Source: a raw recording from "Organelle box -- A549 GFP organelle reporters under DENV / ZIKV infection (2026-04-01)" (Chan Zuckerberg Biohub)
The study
Live A549 human lung adenocarcinoma cells, each well carrying one GFP-tagged organelle marker, were imaged in 3D every 6 h on a spinning-disk confocal, uninfected or infected with Dengue or Zika virus. With this marker there are 16 uninfected, 17 Dengue and 17 Zika fields, two wells per condition.

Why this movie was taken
It is one uninfected control field (well C2) of a collection made to follow organelles over time with and without virus; it was not chosen for what it shows. Left panel: GFP-tagged EEA1, a marker for early endosomes, as a maximum projection that may not span the whole cell depth, reduced in size, gamma 0.7, fixed contrast; the brightest parts can saturate. Right panel: label-free phase of the same field, one plane. 0.352 µm per pixel. Only 4 frames, at 0, 6, 12 and 18 h after the first frame, so cells can move, divide or detach unseen between frames. No virus was added to this well. No correction for bleaching, drift or focus was added, and no nuclear or membrane channel is shown.

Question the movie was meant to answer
Without virus, what do the EEA1 signal and the cells' shape, number and position look like over 18 h, and does anything change, as a baseline for infected wells?

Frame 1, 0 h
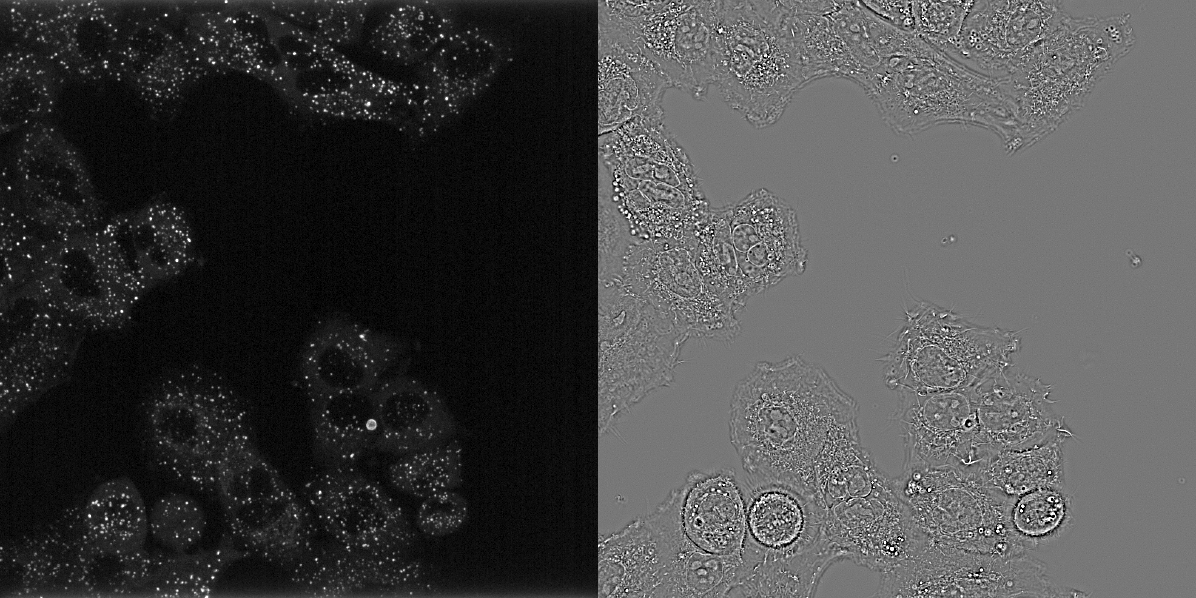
These A549 epithelial cells sort what they take in through early endosomes, which GFP-tagged EEA1 marks. From other work, EEA1 is recruited from the cytosol by Rab5 and the lipid PI3P, and tethers incoming vesicles so that they fuse; cargo is then recycled or passed to late endosomes and lysosomes. Dengue and Zika enter by endocytosis, so this virus-free well shows how much the compartment and the cells vary on their own over 18 h.

At the start the compartment looks active and dispersed: each cell holds many separate EEA1 puncta throughout its cytoplasm, over a faint haze that is probably cytosolic EEA1, while nuclei of flat cells stay dark. Puncta number and brightness differ between neighbours, perhaps through unequal expression or cell thickness. One cell in the lower cluster carries a ring about 3 µm across with a matching round body in phase, possibly a swollen endosome or macropinosome, though engulfed debris is possible.

The cells form adherent islands around a large cell-free space, with thin, ruffled margins facing it, so they have room to spread or migrate. Three rounded cells among the lower islands still contain puncta but are not alike. The most spherical shows no nuclear outline in phase, and haze fills its centre, as expected if the nuclear envelope has broken down in mitosis. Its larger neighbour keeps a nuclear outline and the smallest, rich in refractile droplets, keeps a dark zone, so these may be entering or leaving division or only loosely attached; no DNA marker decides.

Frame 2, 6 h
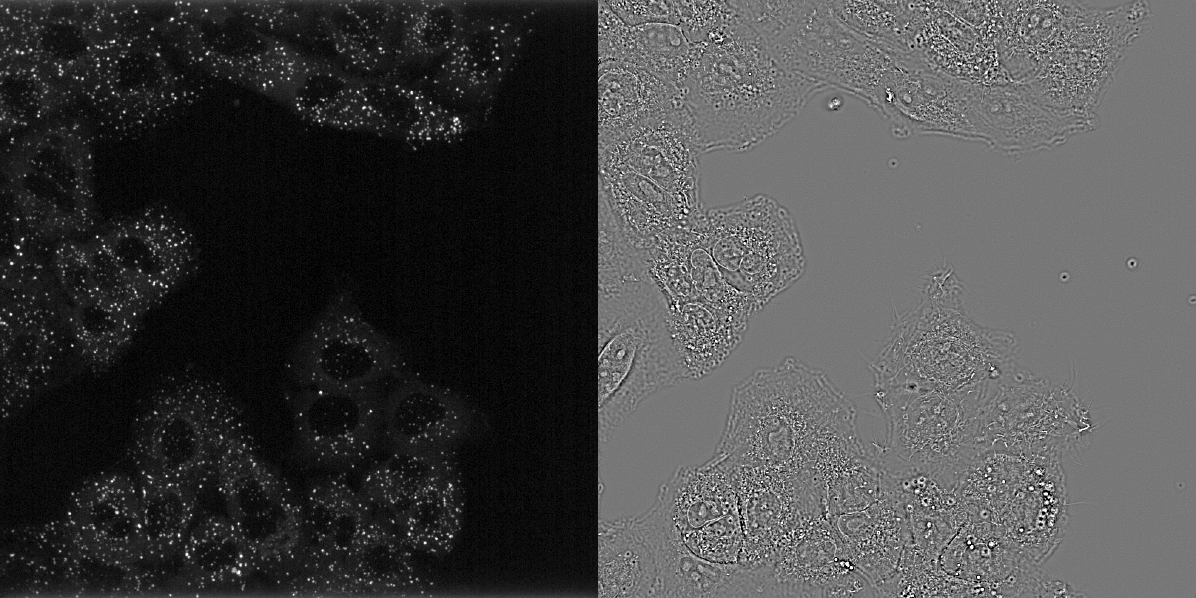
The cells have spread and moved at their free edges while keeping their early endosomes dispersed, so ordinary migration and shape change need no visible reorganisation of this compartment. The upper island has advanced a broad, thin lamella that smooths its scalloped margin, and the top cell of the lower cluster now extends a tapered protrusion into the open space; actin-driven protrusion with new adhesions probably powers both. EEA1 puncta are sparse in these thin margins and still crowd the thicker cytoplasm around the nuclei.

None of the three rounded cells remains a sphere. Where the largest stood with one nuclear outline, a still plump cell now holds two nuclei side by side, with no cell border visible between them, which suggests nuclear division with cytokinesis unfinished or failed; a border hidden outside this focal plane is possible. Flat cells with puncta occupy the sphere's place. The droplet-rich cell has probably re-spread, because a flat cell at its position carries a similar row of refractile droplets. Together this favours recovery over death, although no division was caught and replacement by neighbours remains possible. The large EEA1 ring and its round body are gone. In HeLa cells, EEA1 on virus-carrying macropinosomes peaks about 15 min after uptake begins and then falls (PMC4973667), so six hours would be ample, but expelled debris would look the same.

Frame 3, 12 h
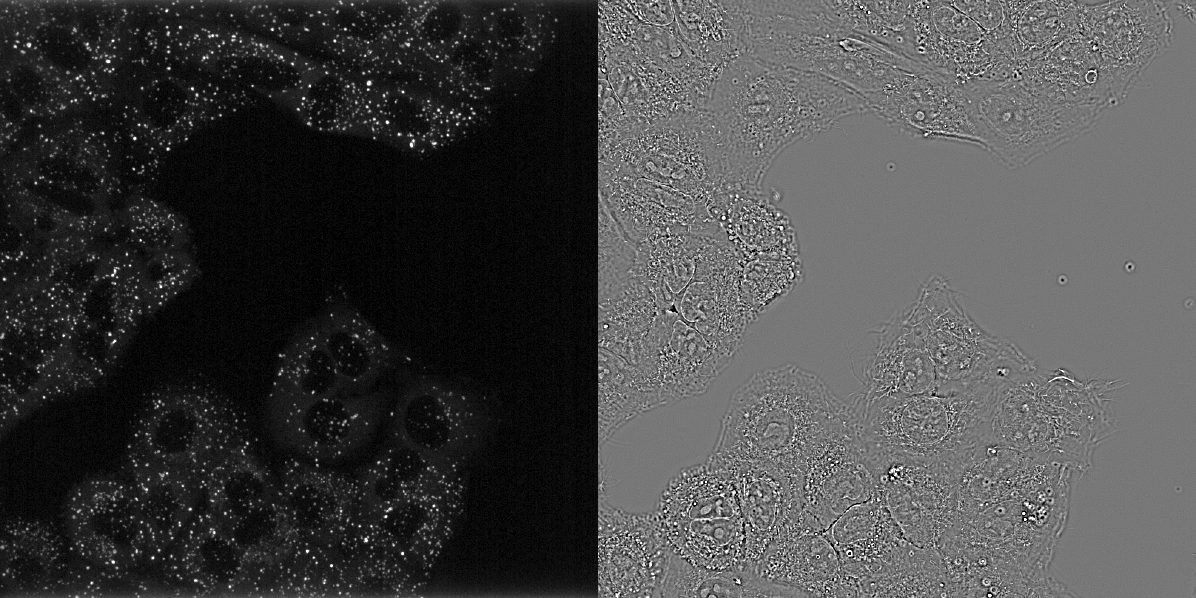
The cells are probably multiplying as they spread, passing a working early-endosome population to their daughters. Where one cell with a single nucleus capped the lower cluster at 6 h, two smaller nuclei now lie side by side, with a cell border between them in phase. At the tip of the left island, two compact, granular cells occupy the place of one broad cell. Both pairs suggest recent division, though neither mitosis was caught and a neighbour could have moved in. Each new cell holds many EEA1 puncta; with so many dispersed endosomes, random partitioning would give each daughter a share.

Not every pair of nuclei has been separated. In the lower left of the cluster, the two nuclei seen at 6 h are still pressed flat against each other, with puncta around both and no border crossing the shared cytoplasm. The cell is probably binucleate, so cytokinesis can fail, or stall for hours, without virus.

The bay between the upper and left islands has partly filled as edge cells spread into it, while much of the central space stays open. Puncta remain separate, without lasting collapse around nuclei or obvious brightening. The cell beneath the new upper pair still has few puncta over a diffuse haze, so cell-to-cell differences can persist for hours without virus.

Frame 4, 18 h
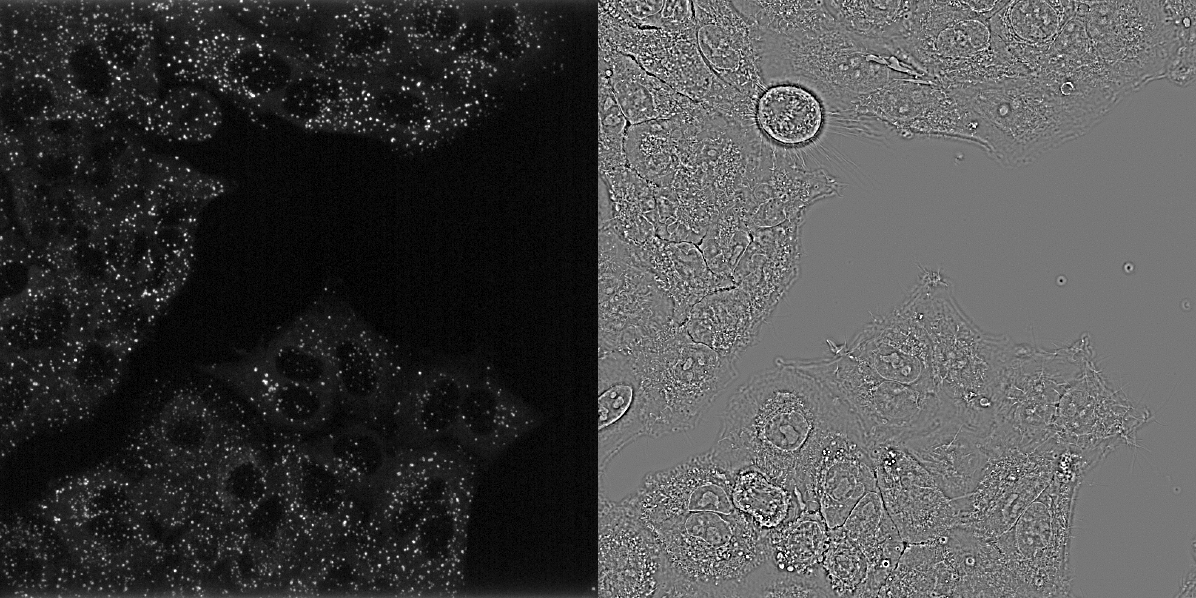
The cells keep growing and migrating, and one has probably entered mitosis. Where a broad cell had spread into the bay between the upper and left islands, a smooth, refractile sphere about 20 µm across now sits, with fine fibres radiating onto the vacated substrate. These are probably retraction fibres, left attached as cortical tension rounds the cell, so the bay partly reopens. Its EEA1 puncta remain separate, and the large dark nucleus seen at 12 h is reduced to a fainter central zone. The intact outline favours mitosis over death, but detaching interphase cells can also round and leave such fibres (PMC10165398), and no chromosomes are visible to decide.

A second cell has rounded in the lower cluster, next to the probable binucleate cell, whose two nuclei still touch. This one has a rough edge and no clear nucleus where a flat cell with one nucleus lay at 12 h; mitosis or loosened attachment would fit. On the right of the cluster, two smaller nuclei occupy the place of one large one, suggesting another unseen division. The left island's compact pair has flattened, consistent with daughters re-spreading, and a pointed protrusion now extends nearby. The lower cluster has also advanced a process toward that island, with a few bright puncta grouped beside a nucleus.

Elsewhere EEA1 stays punctate and dispersed without a clear brightness trend. Rounding, local clustering and uneven expression therefore belong to the virus-free baseline.

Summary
A549 cells sort internalised cargo in early endosomes. From other work, Rab5 and PI3P recruit EEA1 there to tether vesicles for fusion. At 0 h each cell holds scattered EEA1 puncta over a faint haze, probably cytosolic protein, and three cells in the lower islands are rounded, one probably in mitosis. By 6 h none is a sphere: a plump cell with two touching nuclei stands where one was, and a droplet-rich one has probably re-spread. The upper island has spread a smooth lamella, and puncta stay mostly in the thicker cytoplasm around nuclei. By 12 h paired nuclei at the top of the lower cluster, and a compact pair on the left island, suggest divisions between frames; these cells all contain puncta. By 18 h one cell has rounded in the bay, leaving probable retraction fibres, a second has rounded in the lower cluster, another nuclear pair has appeared there, and the islands have extended new processes. The two touching nuclei stay together from 6 to 18 h, so that cell is probably binucleate. The endosomes remain a dispersed population while cells migrate and probably multiply. Their fusion, cargo sorting and turnover were not observed.

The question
The movie answers it partly. All four frames show EEA1 as separate puncta with dark nuclei in flat cells and no lasting perinuclear collapse. Puncta number about 6.6 per 100 µm² of cell area at 0 h and 7.2 at 18 h, with no brightness trend. The cells do change: they cover about 56% of the field at 0 h and 73% at 18 h, nuclear pairs appear at 6, 12 and 18 h, and rounded cells are present at 0 and 18 h. Cell number probably rises, but cells cross the field edges and no division was caught. Two other uninfected fields, one from each well, also fill in and keep puncta brightness steady, with puncta density rising somewhat more (6.8 to 8.0 and 7.1 to 9.4). Rounding, two touching nuclei, uneven expression, local clustering and a modest rise in density therefore cannot alone indicate infection. The projection may miss cell depth, and bleaching is uncorrected, so subtle changes and the normal range need the remaining uninfected fields.

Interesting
1. The cells at the top of the lower cluster keep sparse puncta over haze from 0 to 18 h, through a likely division, at roughly half the density of the cells just below them. This could reflect inherited expression level, low PI3P, or thin cells. The difference is fairly clear, the cause unknown. Lineage tracking with a PI3P probe and Rab5 and endogenous EEA1 staining would separate these.

2. Rounded cells at 0 and 18 h keep separate puncta, so EEA1 probably stays on endosomes through mitosis, helping daughters share them. This fits other work, where EEA1-positive vesicles lie dispersed in the mitotic cytoplasm and are scarcer on the spindle (PMC6163544). Confidence is moderate about the puncta, lower about mitosis. A DNA marker, frames every few minutes and puncta counts in both daughters would test it.

3. One cell holds two touching nuclei, with no border seen between them, from 6 to 18 h, where a rounded cell with one nuclear outline stood at 0 h. Failed or delayed cytokinesis is likely, but a border outside the focal plane is possible. Membrane and DNA markers would decide, and counting such cells would show whether they are common without virus.

4. The 3 µm EEA1 ring at 0 h, gone at 6 h, surrounds a phase-visible body. It could be a macropinosome, a swollen endosome or engulfed debris; confidence in any one is low. Fluorescent dextran, a PI3P probe and fast imaging would show its origin and how long it keeps EEA1.

